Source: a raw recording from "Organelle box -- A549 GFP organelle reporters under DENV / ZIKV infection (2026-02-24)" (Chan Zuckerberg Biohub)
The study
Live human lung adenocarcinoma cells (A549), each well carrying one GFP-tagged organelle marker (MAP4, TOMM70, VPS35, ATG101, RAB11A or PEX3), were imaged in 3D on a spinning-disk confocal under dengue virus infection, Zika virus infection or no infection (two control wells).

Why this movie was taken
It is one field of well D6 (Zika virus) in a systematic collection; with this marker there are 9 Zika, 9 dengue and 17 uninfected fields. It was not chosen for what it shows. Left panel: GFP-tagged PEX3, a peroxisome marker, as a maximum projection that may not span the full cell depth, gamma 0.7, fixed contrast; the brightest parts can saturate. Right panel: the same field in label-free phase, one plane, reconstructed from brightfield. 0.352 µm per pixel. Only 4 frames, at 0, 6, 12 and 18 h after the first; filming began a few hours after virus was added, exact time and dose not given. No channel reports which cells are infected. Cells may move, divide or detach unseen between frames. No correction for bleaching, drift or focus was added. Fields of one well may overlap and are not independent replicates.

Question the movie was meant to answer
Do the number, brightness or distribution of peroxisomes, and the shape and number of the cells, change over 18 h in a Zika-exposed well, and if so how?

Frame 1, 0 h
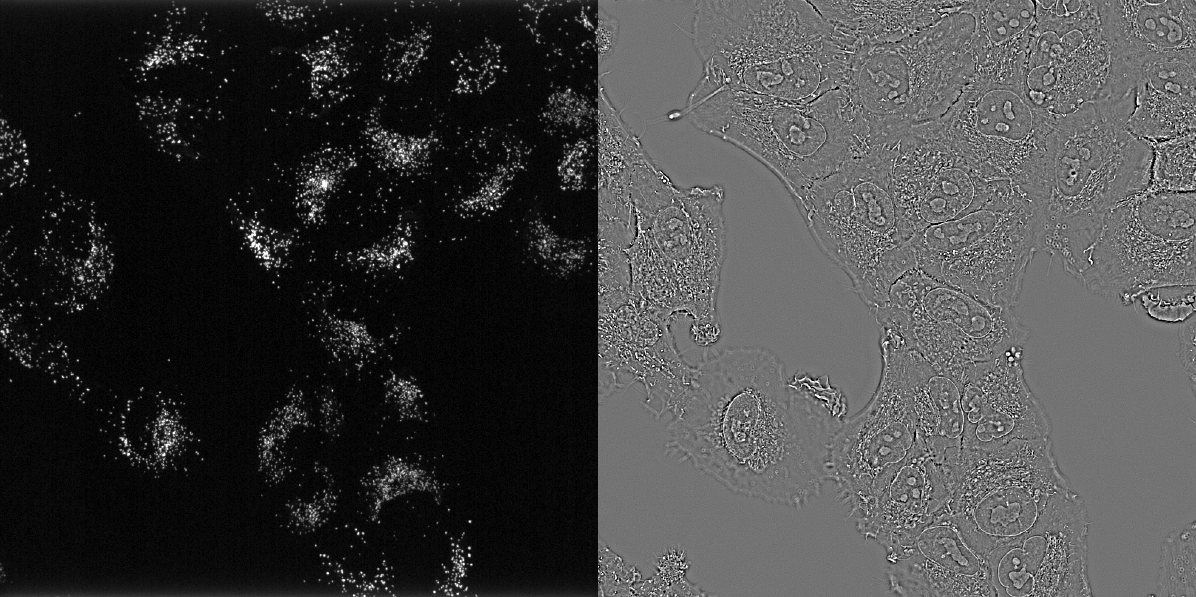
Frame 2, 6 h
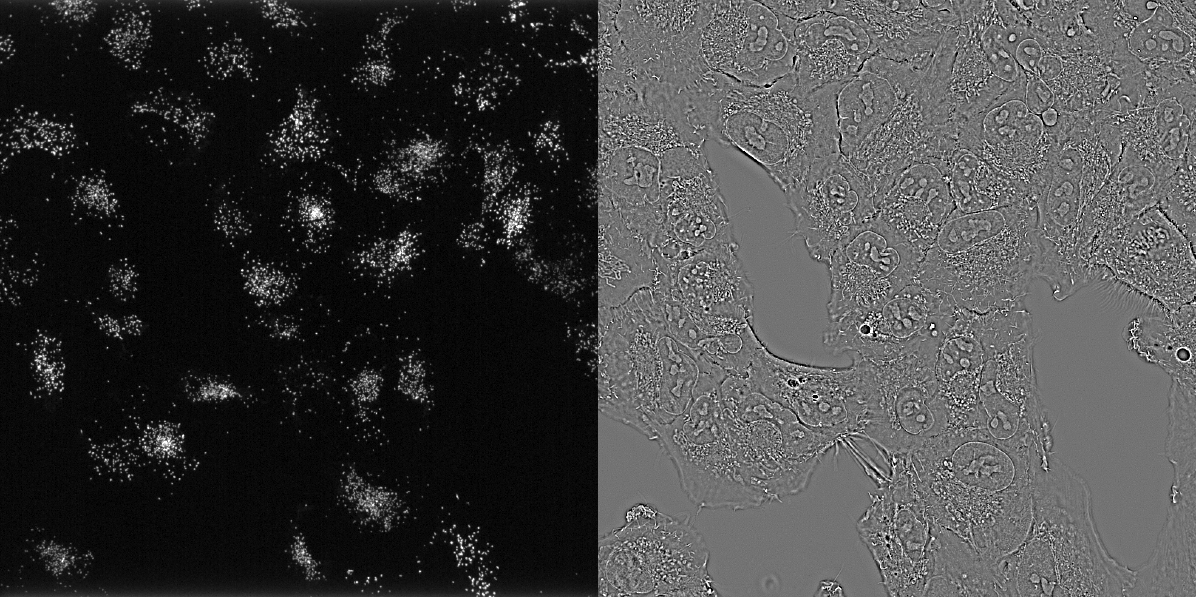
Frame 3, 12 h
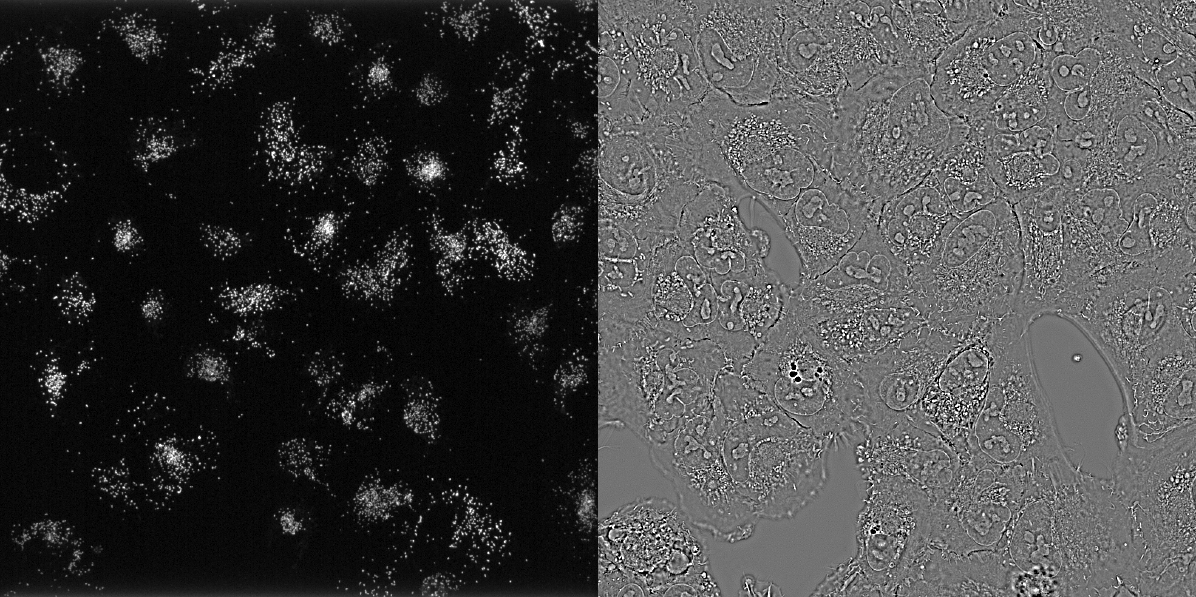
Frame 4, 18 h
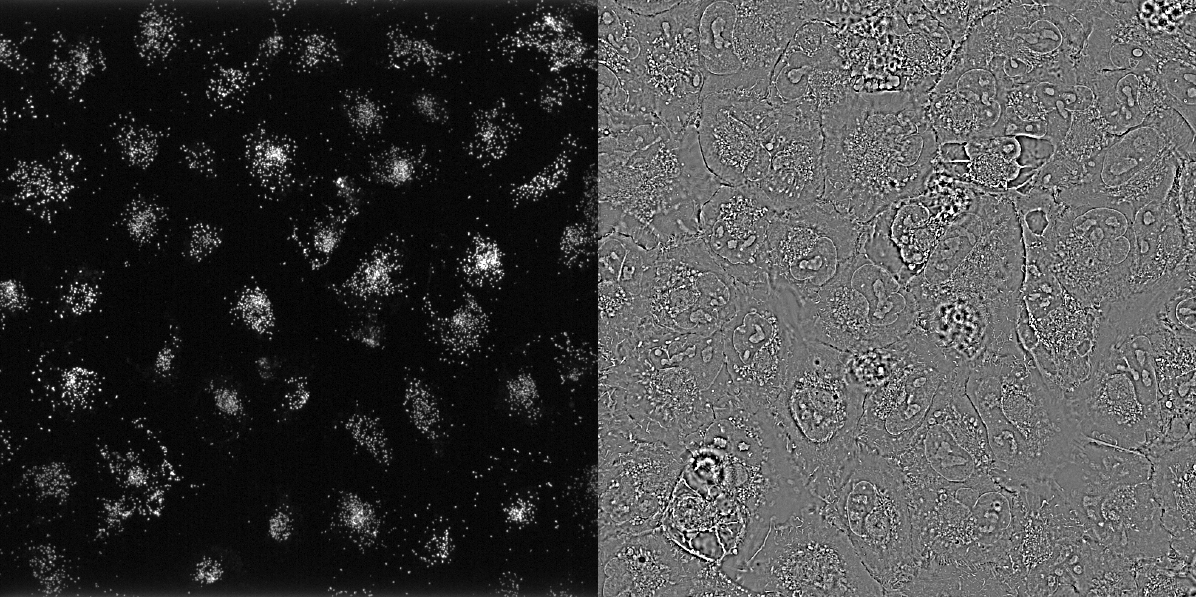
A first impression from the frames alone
Compact vacuolated cells carry hazy PEX3-GFP with few puncta, and one also has irregular bright clumps. Seen: at 18 h two compact vacuolated cells line up with dim smooth PEX3-GFP and few puncta. A third combines haze with a few coarse bright clumps. Surrounding cells keep many sharp puncta. Known: when peroxisomes are absent, PEX3 can insert into other membranes such as mitochondria or ER, and Zika has been reported to reduce peroxisomes. Inference: this may be cell-by-cell peroxisome loss with PEX3 mislocalised or clumped late in damage, not a gradual loss across the field. Out-of-focus light from raised cells, autofluorescence of dying cells, pexophagy or low expression could look the same. Other abnormal cells keep full clusters, so vacuolation alone does not predict the loss.

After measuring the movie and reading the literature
Two of three bubbly cells look peroxisome-poor
At 18 hours in a Zika-exposed culture, two of three compact bubbly cells have unusually weak peroxisome signal and all three hold a soft bright clump, but their remaining spots are normally sharp and similar dimness occurs in other damaged cells, including in uninfected wells, so true peroxisome loss cannot be told from ordinary cell damage or unseen depth.

The tests that would decide this, a z-stack, a GFP-free channel, a viral stain and a second organelle marker, cannot be run on these movies. The test that could be run on the 'haze' came out against it.

Three compact, bubbly cells at 18 h were said to carry hazy PEX3-GFP with few puncta. Two of three are clearly dim: 0.035 and 0.022 against a median of 0.114 in 44 other clusters, with 6 and 2 strong puncta against 19. The third is low but within range, at 0.059 and 11. All three contain a soft bright clump, not only one. In A and C it makes the cell softer than all 44 references when discs are centred on the GFP. Once the clump is masked, the remaining signal is as sharp as elsewhere (1.27-1.41, or 1.15-1.27 GFP-centred; median 1.29). The diffuse share is ordinary as well.

Dim damaged bodies are not special to this field or to Zika. In infected fields 10 of 18 hand-picked bodies, counted as cell-frames, fall below their frame's 10th percentile, across all four infected movies. Among damaged, raised or debris bodies in two uninfected movies 3 of 4 do. Eight of 18 do not, and one with similar texture has full puncta. No uninfected body is equally vacuolated, so the strict control is missing, and one well per virus cannot show a virus effect.

My reading is non-specific dimming in damaged, probably rounded cells, with GFP partly outside the imaged depth or lost and partly clumped. The projection may not span the cells and could alone remove puncta. Overlap with a flat neighbour and coarse phase texture suggest height, but vacuoles would also coarsen phase. Sharp remaining spots speak against plain defocus, and blurring a normal cluster makes it far softer than seen. Real loss within damaged cells therefore stays open at about 22%. Relocation of PEX3 predicts extra diffuse signal, which is not found; a finer pattern could be unresolved.

The first reader's remark that loss is not field-wide holds here: typical cluster brightness and spot density are level from 0 to 18 h. The cells could not be traced from 12 h.

The nearest print, PMC6678468, reports fewer peroxisomes in Zika-infected astrocytes and U251; PMC8874546 shows capsid-driven loss in A549. PEX3-GFP relocation in PEX3-deficient cells is also known. No source paper was found. What remains new is two dim cells and three clumps of unknown cause, which is of low interest.

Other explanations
1. Peroxisome loss or degradation (including pexophagy) inside damaged cells, without relocation (about 22%). For: few strong puncta in A and B, with sharp survivors. Against: C is borderline; 8 of 18 damaged bodies keep normal signal; unseen depth. Needs the z-stack and PMP70 or catalase stain; cannot be run.
2. Peroxisome loss with PEX3 moved to mitochondria or ER (about 5%). For: PEX3-GFP goes to mitochondria in PEX3-deficient cells. Against: no excess haze and no resolvable network. Lower projected signal is weak evidence, since a maximum projection does not conserve total signal. Needs a mitochondrial or ER marker; cannot be run.
3. Low expression before damage (about 8%). For: healthy-looking uninfected cells can be as dim (0.034 and 0.047, 2 strong spots each). Against: A and B both dim by chance is less likely, and low expression does not explain the clumps. Needs tracking; A and B could not be followed from 12 h.
4. Autofluorescence of dying cells, especially the clumps (about 5%). Needs a GFP-free channel; cannot be run.

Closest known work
Nearest: PMC6678468 (opened by passages). Zika lowers PMP70-positive peroxisomes by 60-70% at 48 h in fetal astrocytes, lowers PEX3 and other PEX proteins from 24 h, and reduces peroxisomes in U251. Same: Zika and fewer peroxisomes. Differs: fixed cells identified as infected, other cell types, later; no link to vacuolated cells in the passages read.
PMC8874546 (opened by passages): Zika capsid lowers peroxisome abundance in A549 without needing PEX19 binding. Same cell line; transfected capsid, fixed cells.
PMC4172262 (opened by passages): PEX3-GFP goes to mitochondria in PEX3-deficient cells at 24 h and in high expressers; no virus.
PMC9555206 (opened by passages): Zika vacuoles and paraptosis-like death in neural progenitors, citing Monel 2017 (not opened); no peroxisome marker in the passages read.
PMC7381349 (opened by passages): organelle changes under Zika; one passage mentioning peroxisomes. PMC5064655 (opened by passages; abstract): PEX3 enters the ER; no virus.
Left as new: only a live view of two dim cells and three clumps, of unknown infection.

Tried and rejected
Corrected after the check: my first report said only one other body was as soft, and used discs of unequal size and a reference that included A-C. With equal discs and a clean reference, two more DENV_8 bodies (0.96, 1.05) and two Zika bodies (0.99, 0.87) are also soft, and C is not an outlier in brightness. I also compared all three cells with the dimmest group; for A and C, GFP-centred, the right groups have only 1 of 55 and 3 of 96 uninfected clusters at or below 1.00, so their softness is rarer than I first said. Masking then showed that it comes from the clump.
Rejected: out-of-focus haze as the main account, dimming alone or blur of a normal cluster as cause of softness, field-wide gradual loss in this field, tracking back to 12 h. A first phase detector picked up normal cytoplasm; the second still picks cell edges, so bodies were chosen by eye and not blind.

